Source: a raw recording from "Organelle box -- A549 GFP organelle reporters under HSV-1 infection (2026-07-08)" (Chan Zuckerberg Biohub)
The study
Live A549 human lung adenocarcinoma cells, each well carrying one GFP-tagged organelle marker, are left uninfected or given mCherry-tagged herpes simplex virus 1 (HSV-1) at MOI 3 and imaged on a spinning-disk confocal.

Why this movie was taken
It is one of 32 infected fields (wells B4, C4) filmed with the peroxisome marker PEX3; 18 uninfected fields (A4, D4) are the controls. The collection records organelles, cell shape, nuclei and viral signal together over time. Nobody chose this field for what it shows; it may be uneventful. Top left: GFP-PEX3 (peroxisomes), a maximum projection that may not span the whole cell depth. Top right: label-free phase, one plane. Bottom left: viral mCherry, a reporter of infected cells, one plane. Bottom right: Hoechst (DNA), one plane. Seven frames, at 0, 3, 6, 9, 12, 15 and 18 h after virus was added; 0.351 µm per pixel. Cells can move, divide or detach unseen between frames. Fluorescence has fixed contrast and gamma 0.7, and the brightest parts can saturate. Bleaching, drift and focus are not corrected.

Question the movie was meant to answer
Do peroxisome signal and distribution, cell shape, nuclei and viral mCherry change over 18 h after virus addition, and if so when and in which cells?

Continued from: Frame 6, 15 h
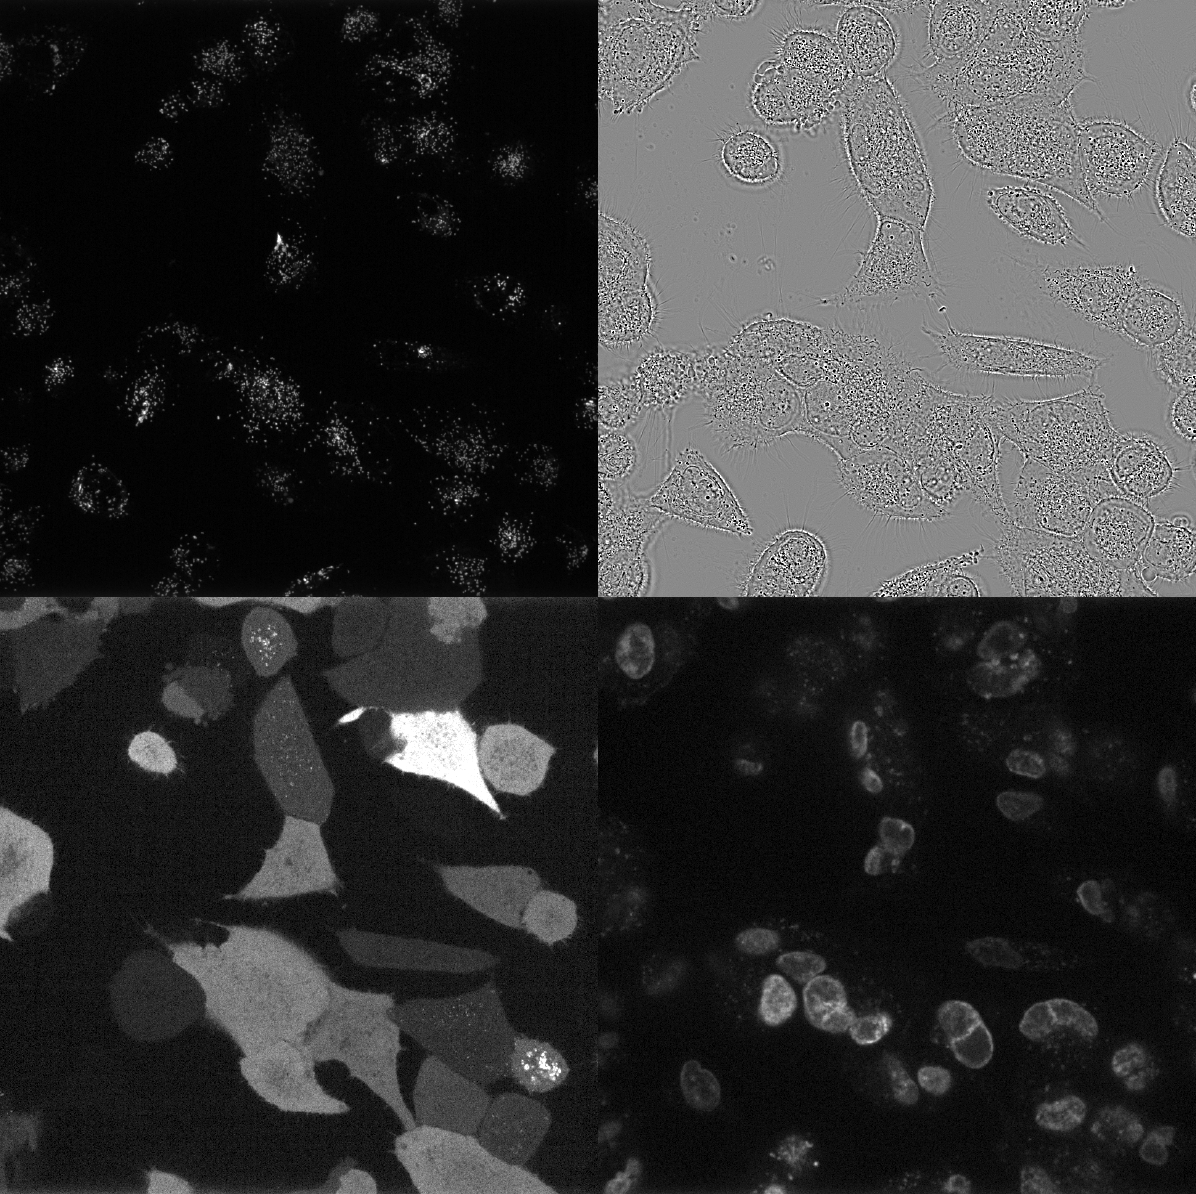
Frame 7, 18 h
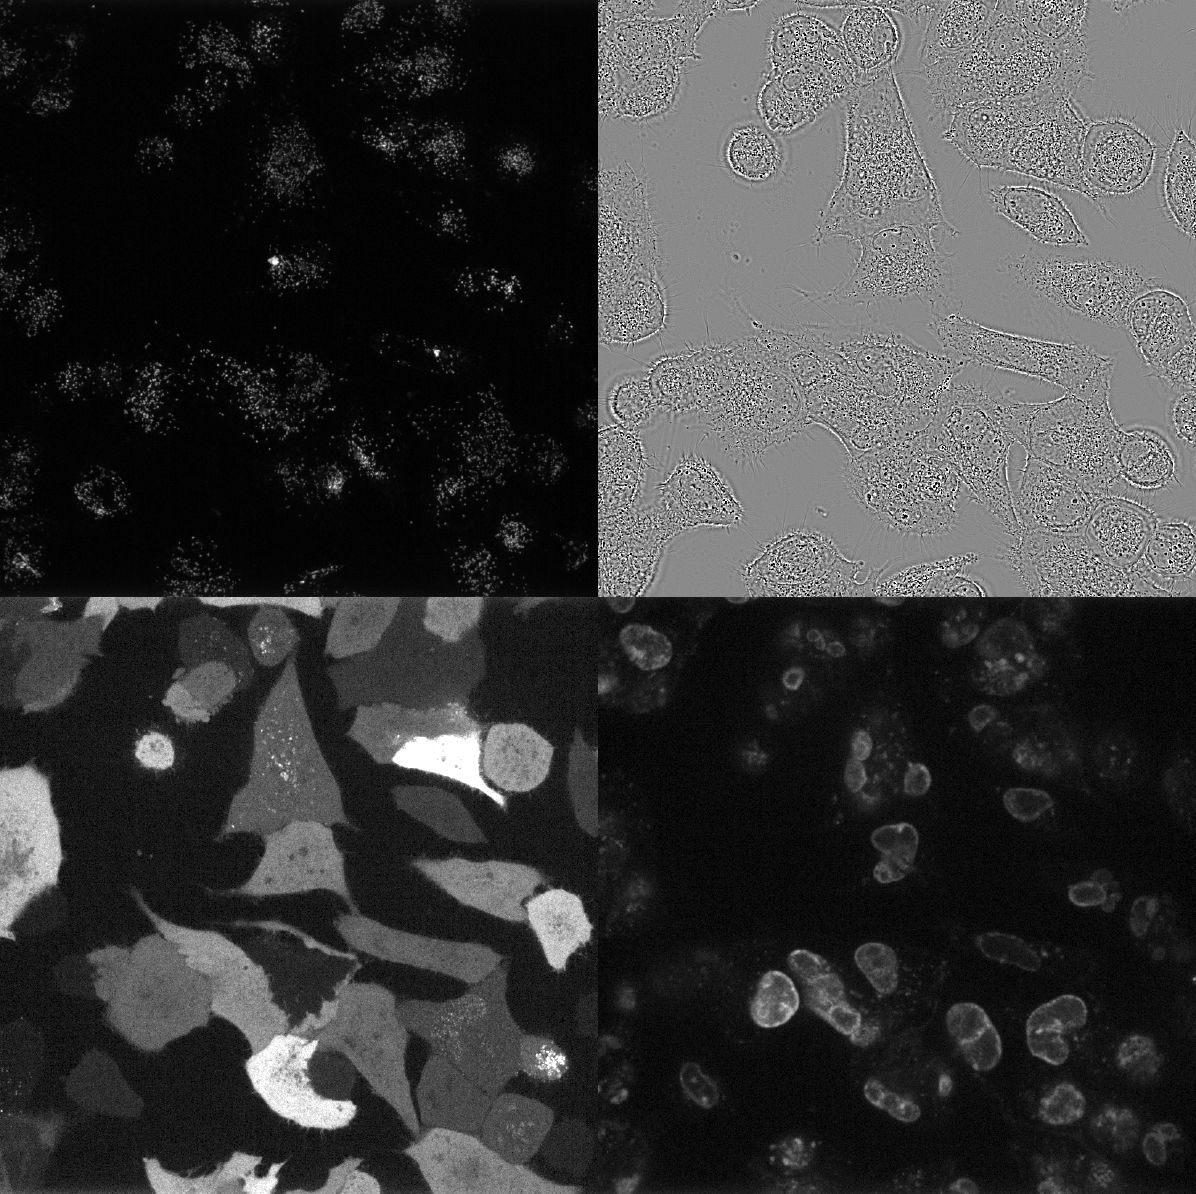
Infection has now reached nearly every cell, with late starters switching on the reporter while advanced cells keep accumulating it; mCherry marks close to 90% of the cell-covered area. The triangular cell that was at background at 15 h is now weakly positive, and an isolated spindle-shaped cell that was only just detectable has brightened, so both were probably infected but lagging, or infected later by neighbours. The cell below the broad positive one is now near saturation with a sharp boundary, which argues against the fusion I left open at 15 h. mCherry puncta have grown and gathered centrally in the tall cell, perhaps as perinuclear viral assemblies or aggregates.

The cells still do not round up together. The tall cell has spread, and in the central group a strongly positive cell now curves around a much dimmer neighbour, showing that infected cells still move and reshape.

More nuclei show DNA rims around darker interiors, including the late triangular cell's, consistent with replication compartments pushing chromatin outward. Individual peroxisomes look slightly dimmer, but total GFP-PEX3 has not fallen further since 15 h and more peroxisomes are detected, perhaps as respreading cells bring them back into view. This small recovery leaves the signal far below its early level, so it is no infection-linked increase.

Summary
HSV-1 releases its genome into the nucleus, expresses its genes in stages and copies its DNA in compartments that push host chromatin aside. Until 6 h the A549 cells migrated, and one early mitotic cell left mitosis, while viral mCherry stayed at background. Some margins had retracted by 6 h. By 9 h the layer had opened into gaps, and a subset of cells expressed the reporter. Expression then spread from about a sixth of the cell-covered area at 9 h to half at 12 h and nearly 90% at 18 h, but unevenly, as expected if cells differ in viral dose or in when they start expressing viral genes. Some late cells may instead have been infected by neighbours. DNA hollows with bright rims were hinted at by 9 h, clear in one cell at 12 h and widespread by 18 h, consistent with growing replication compartments. Cells thinned out through detachment or movement, yet many survivors stayed attached, and some respread. GFP-PEX3 continued to mark discrete peroxisomes, but its signal fell between 6 and 12 h and then levelled off.

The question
Largely yes. Viral mCherry is absent through 6 h, present in some cells at 9 h and in nearly all by 18 h. Cell shape changes too: cover falls from 97% at 6 h to 71% at 12 h, while three uninfected fields from two wells spread to 94–97% by 18 h, so gap opening goes with infection. Within the field, though, positive cells range from rounded to broad, and reporter-negative cells retract too. Nuclei change convincingly in individual cells, especially the triangular positive one from 12 h; initial lobing, Hoechst dimming (also in controls) and focus limit a count. GFP-PEX3 per cell-covered area falls about 40% from 6 to 12 h, against 6% or less in the controls, and two other infected fields also decline. Bleaching alone therefore does not explain it. Reduced PEX3 production, peroxisome loss or thickened cells exceeding the projection could, and the brightest reporter cells are not the dimmest in PEX3. No increase or consistent redistribution of peroxisomes appears.

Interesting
Retraction begins before the reporter is detectable. Uninfected layers close their gaps over the same hours, so light or culture stress alone is unlikely. The incoming virion host shutoff protein lowers integrin-adhesion and matrix gene expression, with protein loss by 8 h in fibroblasts (PMC7925104), a plausible cause not tested here. UV-inactivated virus, a virus lacking that protein and finer time sampling would test it.

Two cells carry mCherry puncta from 9 h, and these brighten while their diffuse signal stays moderate compared with the brightest cells. They may be viral assemblies, reporter aggregates or lysosomes. The puncta are clear; their identity is not. Capsid, glycoprotein and LAMP1 staining, with electron microscopy, could identify them.

Fine Hoechst puncta outside the nuclei invite a viral reading, but here they rise by 6 h and do not increase later, and they become more numerous in uninfected fields. They are more likely dye in lysosomes, cytoplasmic DNA or mycoplasma than a product of infection. Mycoplasma testing and lysosome staining would tell.

